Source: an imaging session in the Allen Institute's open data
# A few degrees of gaze switch some cells on and off in mouse visual cortex

One neuron in this mouse's primary visual cortex answered its favourite photograph on about half of the showings, and seemed to do so at random. It was not random. With the eye in one position the cell answered 5 of 168 flashes. With the eye turned roughly five degrees, it answered 160 of 165. Its near neighbour favoured the same photograph and much the same gaze, but fired when the picture vanished.

These cells were meeting the pictures for the first time, in an hour that the mouse split in two. It worked for 35 minutes, then quit, and later ran again without working. That sequence pulls apart things that usually travel together. The picture selected which cells fired, the eye's position gated some of them, and the population responded twice as strongly during running. Whether the mouse was still working for water made surprisingly little difference to the total.

## The circuit and the experiment

Excitatory neurons in layer 2/3 of the primary visual cortex (V1) combine signals from layer 4 with local inhibition and feedback, and send the result to higher visual areas. Each responds to a pattern of light and dark in one small region of the retina, its receptive field. Here 113 such cells, 175 micrometres deep, were imaged 31 times a second in a head-fixed male mouse on a running disc. (Perhaps a fifth look more like dendrites than cell bodies.) They carried the calcium indicator GCaMP6f, and responses are given as fractional changes in fluorescence (ΔF/F). Imaging of this kind misses most isolated spikes (Huang et al., 2021, eLife), so a cell that "answers" has probably fired a burst, and a silent cell may still be firing a little.

A photograph appeared for a quarter of a second every three quarters of a second. It repeated until one of seven others replaced it, and a lick just after the change earned water. Occasionally a flash was omitted. The mouse had learned the task with other photographs, so all eight were new. Five minutes of grey screen came before and after the task, and a short film, shown ten times, ended the session.

The tissue began to respond 50 to 80 milliseconds after each flash. Much of that signal came from the mesh of axons and dendrites around the cell bodies, and the numbers below exclude this shared glow as far as possible. Of the 113 cells, 59 distinguished among the pictures, where chance would give about one. Twenty-five of those answered at least a tenth of the flashes of their best picture. These "regular responders" produced three quarters of all picture-evoked activity.

## Small eye movements switch the strongest cells on and off

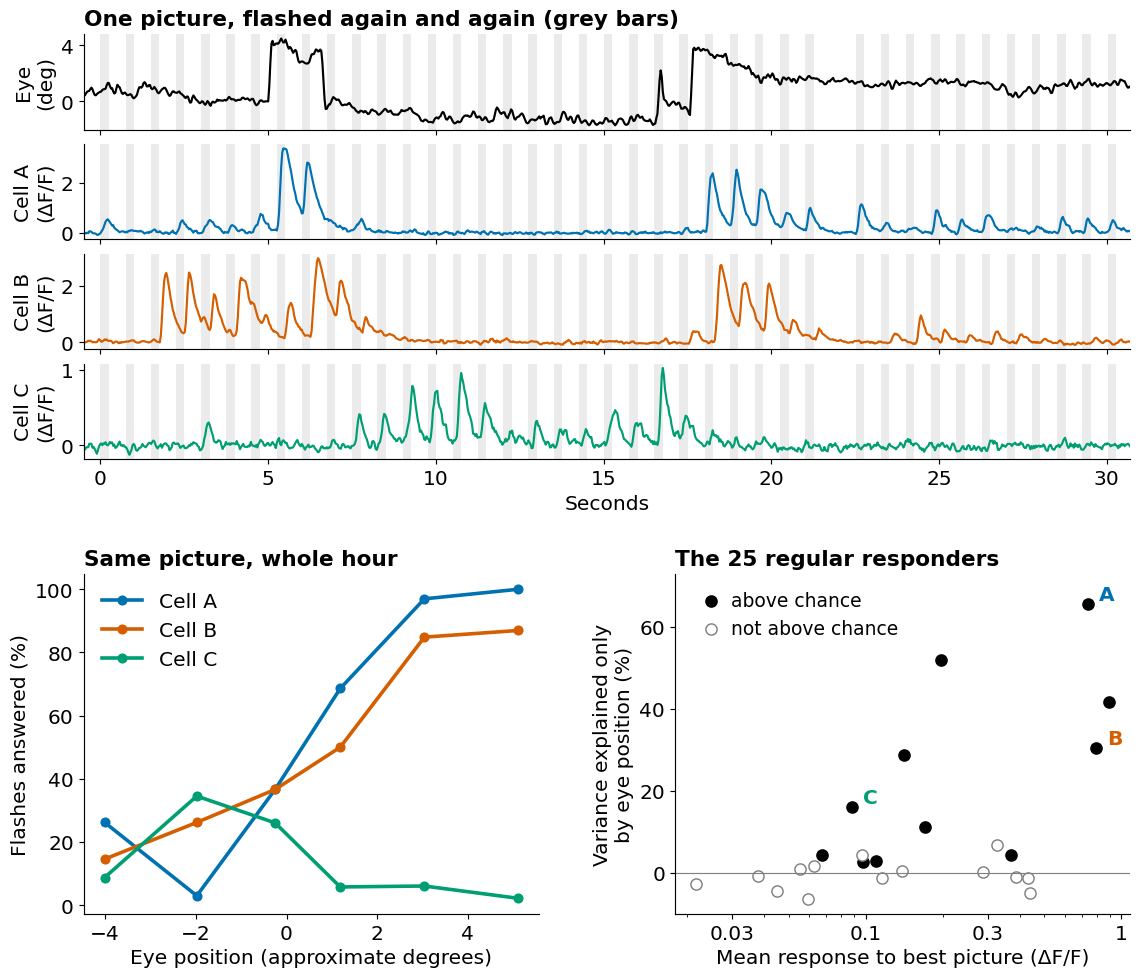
The mouse's head was fixed, but its eye jumped sideways about seven times a minute, typically by some five degrees. (The angles rest on an assumed eye geometry and are approximate.) The top of the figure shows half a minute in which the picture never changed. Cell A, the neuron described above, flared when the eye moved one way. When the eye moved back, cell A fell silent and cell C took over.

Eye position mattered for 11 of the 25 regular responders, beyond what running, pupil size, brain movement, repetition and elapsed time could explain. In the three strongest responders it alone accounted for about 30 to 65% of the flash-to-flash variance in held-out trials. The effect was uneven: the median across all 25 cells was only 3%, and several strong cells showed none.

Cell A's switch worked whether or not the mouse ran. At its good eye position it answered 132 of 133 flashes while the mouse ran and 28 of 32 while it stood. At its worst position the counts were 5 of 138 and 0 of 30. Between the two, running tipped the balance, with 129 of 200 flashes answered against 14 of 90 at rest. Beyond the worst position the cell answered a quarter of flashes, mostly in one early stretch. Responses also followed individual eye jumps. Across 94 jumps made during repeats of one picture, the cells shifted in the direction expected from their gaze preferences 62 times and in the opposite direction 17 times, with 15 ties.

A signal about the eye's position in its socket might scale all of a cell's responses together. One cell argues against that explanation. Between two eye positions, its rate of answering one picture rose from 6% to 83%, its rate for a second stayed near 60%, and its rate for a third fell from 55% to 33%. Its favourite picture therefore depended on where the mouse was looking. Nor did eye position alone drive cell A, which stayed silent through nearly a minute of grey screen at its good position.

The probable mechanism is that the picture slides across the receptive field. Many mouse V1 cells respond to only light or only dark at a given spot, and some have adjacent light and dark zones (Tring et al., 2022, Nature Communications). A small shift can move an edge into or out of register, and a high firing threshold would turn that graded change into a switch. Receptive fields were not mapped here, so this remains an inference.

## Some cells report that one particular picture has gone

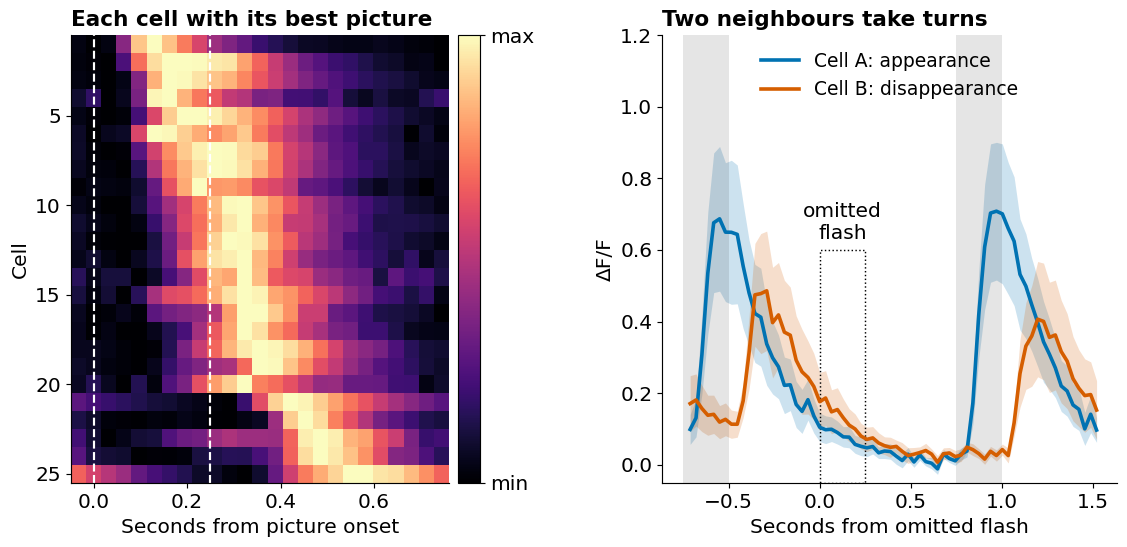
The regular responders divided up the flash in time. Fourteen fired mainly while the picture was on, reaching half their peak at a median of 130 milliseconds. Six straddled its end. Five, at the bottom of the left panel, fired almost wholly afterwards, reaching half their peak 100 to 170 milliseconds after the screen returned to grey.

These late cells were highly selective. On average they fired after 31% of flashes of their best picture and after 0.5% of flashes of the others. They were not keeping time with the rhythm. When their picture was omitted they fired on 3 of 120 occasions, against 33 of 120 after the real flash just before. Responses to picture offset have been noted in this task (Garrett et al., 2020, eLife). In this patch they made up a fifth of the regular responders and included the second strongest, cell B.

Cells A and B lay only one and a half cell widths apart. They preferred the same picture and fired in alternation, which rules out one cell's light leaking into the other. Their response sizes rose and fell together from flash to flash, with a correlation of 0.61. Such shared variability is often read as a sign of connection or common modulation. Here it fell to 0.20 once eye position was allowed for.

A plausible guess is that the two cells watch the same feature with opposite contrast preferences. A dark patch returning to grey is a brightening, so one cell would be driven by the feature's arrival and the other by its removal. Rebound from picture-specific inhibition would also fit, and because every flash had the same length, a very slow response to onset cannot be excluded. In any case, the grey gap between flashes still holds information about which picture has just been shown.

## Running, far more than working, sets the strength of the response

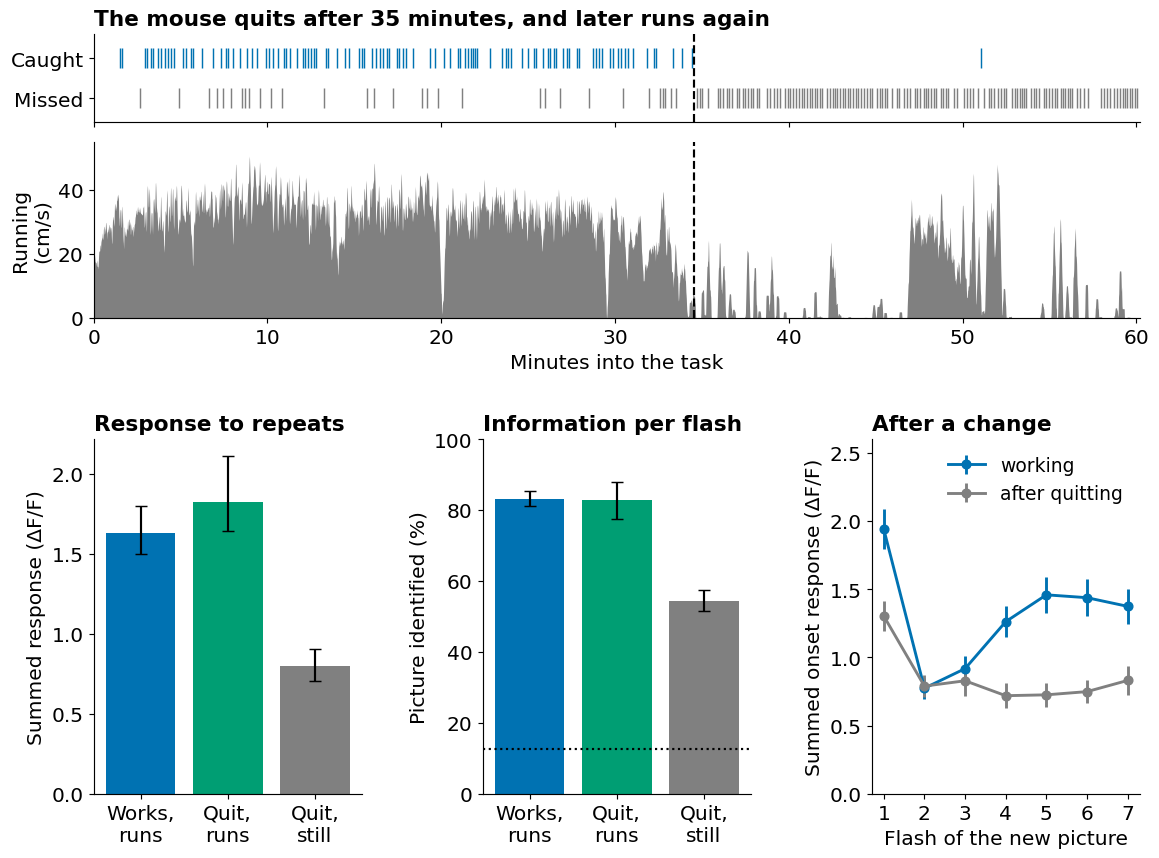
In the first 35 minutes the mouse caught 107 of 138 changes and licked at 3 of 21 sham changes. It ran almost constantly, at a median of 33 centimetres per second. In the remaining 25 minutes it caught 1 of 138 changes and mostly stood still.

When the mouse stood idle, the summed response of the cells to a repeated picture halved, from 1.63 to 0.80. The pattern of activity on a single held-out flash identified the picture 54% of the time, down from 83%, where chance is 12.5%. Taken alone, this looks like a cortex that has lost interest in the task.

But the mouse still ran at times, notably for about five minutes late in the hour, while ignoring nearly every change. On those flashes the response was 1.83 and the picture was identified 83% of the time, as well as during work. After the mouse had quit, 21 of the 25 regular responders answered more strongly during running than during rest. The difference survived when eye position was matched, and the recovery rules out a simple fading of the indicator.

Locomotion is known to raise visual responses in V1 and to recruit several classes of inhibitory neuron (Pakan et al., 2016, eLife). It is the likely cause here. The pupil was also widest during late running, so movement and the arousal that comes with it cannot be separated. What this session shows is that a strong, informative picture signal in these cells did not require the mouse to use it.

## A new picture doubles the response, and an eye jump also raises it

While the mouse worked, the first flash of a changed picture evoked 2.2 times the onset response of the flash before it (95% interval 1.8 to 2.9), typically the old picture's fifteenth. After the mouse quit, the ratio was still 1.9 (1.4 to 2.6). The enhancement therefore needed neither licking nor reward.

The lower right panel above shows what followed. In the idle mouse, the response dropped in one step between the first and second flash and then stayed level. In the working mouse it dipped and rebounded, a shape that largely tracked the animal's feet. After a catch the mouse stopped to drink, and the second flash evoked 62% of the usual response to a repeat. After a miss it ran on, and the figure was 93%. The rebound came as the mouse sprinted off again, and had faded by about the fifteenth flash.

The usual explanation for the change response is adaptation: recently used synapses weaken, and a new picture arrives through rested ones (Hu et al., 2021, PLoS Computational Biology). In keeping with this, an omitted flash evoked almost nothing, but the flash after this longer rest was 26% stronger.

An eye jump raised the next response to an unchanged picture about 1.7-fold in the working mouse, and less certainly about 1.5-fold after it quit, running or still. A jump should also bring rested inputs into play, but that need not be the reason. Across 58 jumps made on the grey screen, with no picture to shift, the cells' event rate more than doubled. V1 is known to receive a non-visual signal from the thalamus during eye jumps (Miura and Scanziani, 2022, Nature), and a burst of arousal could also contribute. Whether jumps fooled the mouse is unresolved. Mistaken licks followed 15% of flashes after an eye jump and 8% of flashes with a steady eye, a difference that could be chance (p = 0.07).

## Missed pictures usually still registered in this patch

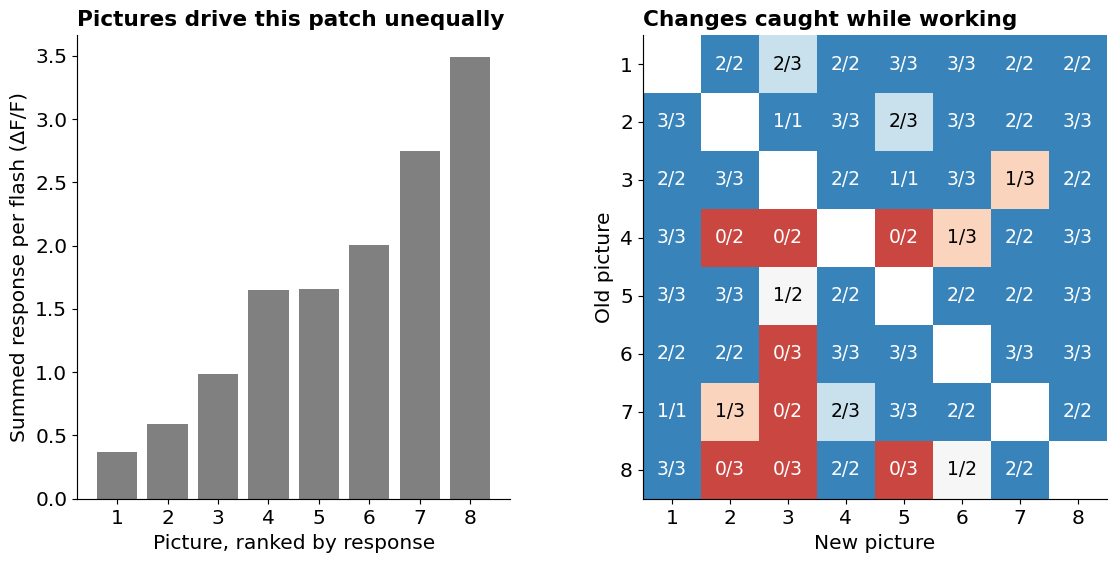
The eight pictures drove the patch very unequally, over a nearly tenfold range. The mouse's errors were unequal too, and they depended on direction. It missed all 15 changes from pictures 4 or 8 to pictures 2, 3 or 5, yet caught all 15 changes between the same pictures in reverse. That grouping was picked out after the fact, but across all pairs direction mattered far more than chance allows.

Such asymmetries are known in this task, and a model built on weakening synapses partly reproduces them (Hu et al., 2021). A reader of V1 that waits for a surge of activity would overlook a weak picture following a strong one. This patch gives that idea little support. The mouse caught 88% of changes towards a picture that drove the patch more strongly and 67% of changes towards a weaker one, but nearly a quarter of arbitrary rankings of the pictures give as large a gap. Picture 1 recruited about one cell at a change, against eight for picture 8, and still the mouse caught it 17 times out of 17, presumably through parts of the visual field that these cells do not cover.

The patch identified the new picture on 29 of the 31 changes that the working mouse missed, and on 98 of the 107 it caught. That reading uses faint signals, probably including some of the surrounding glow. The cells' distinct events alone identified only 21 of the misses, against 92 of the catches. For a given picture, their response was also about a third weaker on misses, a borderline difference. Still, the picture's identity was usually available in V1 when the mouse failed. The failure could lie in too weak a response, in the comparison with the previous picture, or in acting.

## A handful of cells carry each flash

An average flash drew a detectable response from 2.5 of the 113 cells, and 17% of flashes drew none. Seven cells supplied half of all picture-evoked activity. For 21 of the 25 regular responders, no second picture evoked even half the response of the best one.

Single events were brief and very unequal. Large calcium transients fell to half in about 0.2 seconds. Summed over its whole burst, the median event measured 0.34 ΔF/F, one in a hundred reached about 4, and the largest tenth carried 40% of the total. The median cell produced fewer than one event a minute during the task.

The quiet cells were not all unresponsive. The film reliably drove 39 cells, including 15 of the 54 that had shown no picture preference. The ten cells that supplied 60% of the picture activity supplied only 17% of the film activity. Most likely each cell awaits a rather specific feature, and eight photographs seldom put that feature in the right place.

Two unusual cells preferred an empty screen. One produced 14 events a minute during the opening grey period, 0.7 during the task and 2.4 in the closing grey period. The other went from 3.4 to 1.4 and then to 13, whether or not the mouse was running. Inhibition recruited by the pictures may hold both down. Why each favoured a different end of the session is unknown.

## Preferences last the hour, while measured strengths drift

With the mouse running, 21 of the 25 regular responders preferred the same picture in the first 17 minutes as in the last 25. That is about as many as agreed between interleaved sets of trials (22). Activity patterns from the first 17 minutes still identified 71% of late running flashes. The summed response hardly declined as the pictures became familiar, measuring 1.74, 1.46 and 1.60 in successive thirds of the working period.

Beneath that steady total, four cells weakened more than threefold and six strengthened as much. No cell differed that much between interleaved trials. One faint cell lost three quarters of its response while the mouse was still working. Another, probably a dendrite, answered 47 of 49 flashes of its best picture in the first ten minutes and 3 of 44 after the mouse quit, with running and eye position comparable. It apparently remained visible, because the film later drew from it a transient as large as its early ones.

The first of these cells may have been habituating to a once-new picture, since novel pictures are known to drive this cell class more strongly than familiar ones (Garrett et al., 2020). The second may have done the same, or may be an exception that does depend on engagement. But both losses and gains deserve suspicion. The tissue crept sideways by more than a cell's width during the hour, and probably in depth too. Three of the strengthening cells brightened by 6 to 10% against their surroundings, as if coming into focus, and one weakening cell dimmed by 7%. Some of the turnover is probably optical.

## What this session adds

These are observations of one patch of cortex in one mouse, without any intervention. Sparse responses, adaptation and the boost from running agree with much earlier work. The particular lesson is that in a few strong cells, much apparent unreliability had a visible cause. Behavioural state is already known to masquerade as drift in the visual code (Sadeh and Clopath, 2022, eLife). Here a few degrees of gaze also produced seeming noise in single cells, seeming coupling between two neighbours and a seeming change of preference. At least some layer 2/3 neurons probably report what falls on the retina far more faithfully than their responses to "the same picture" suggest.

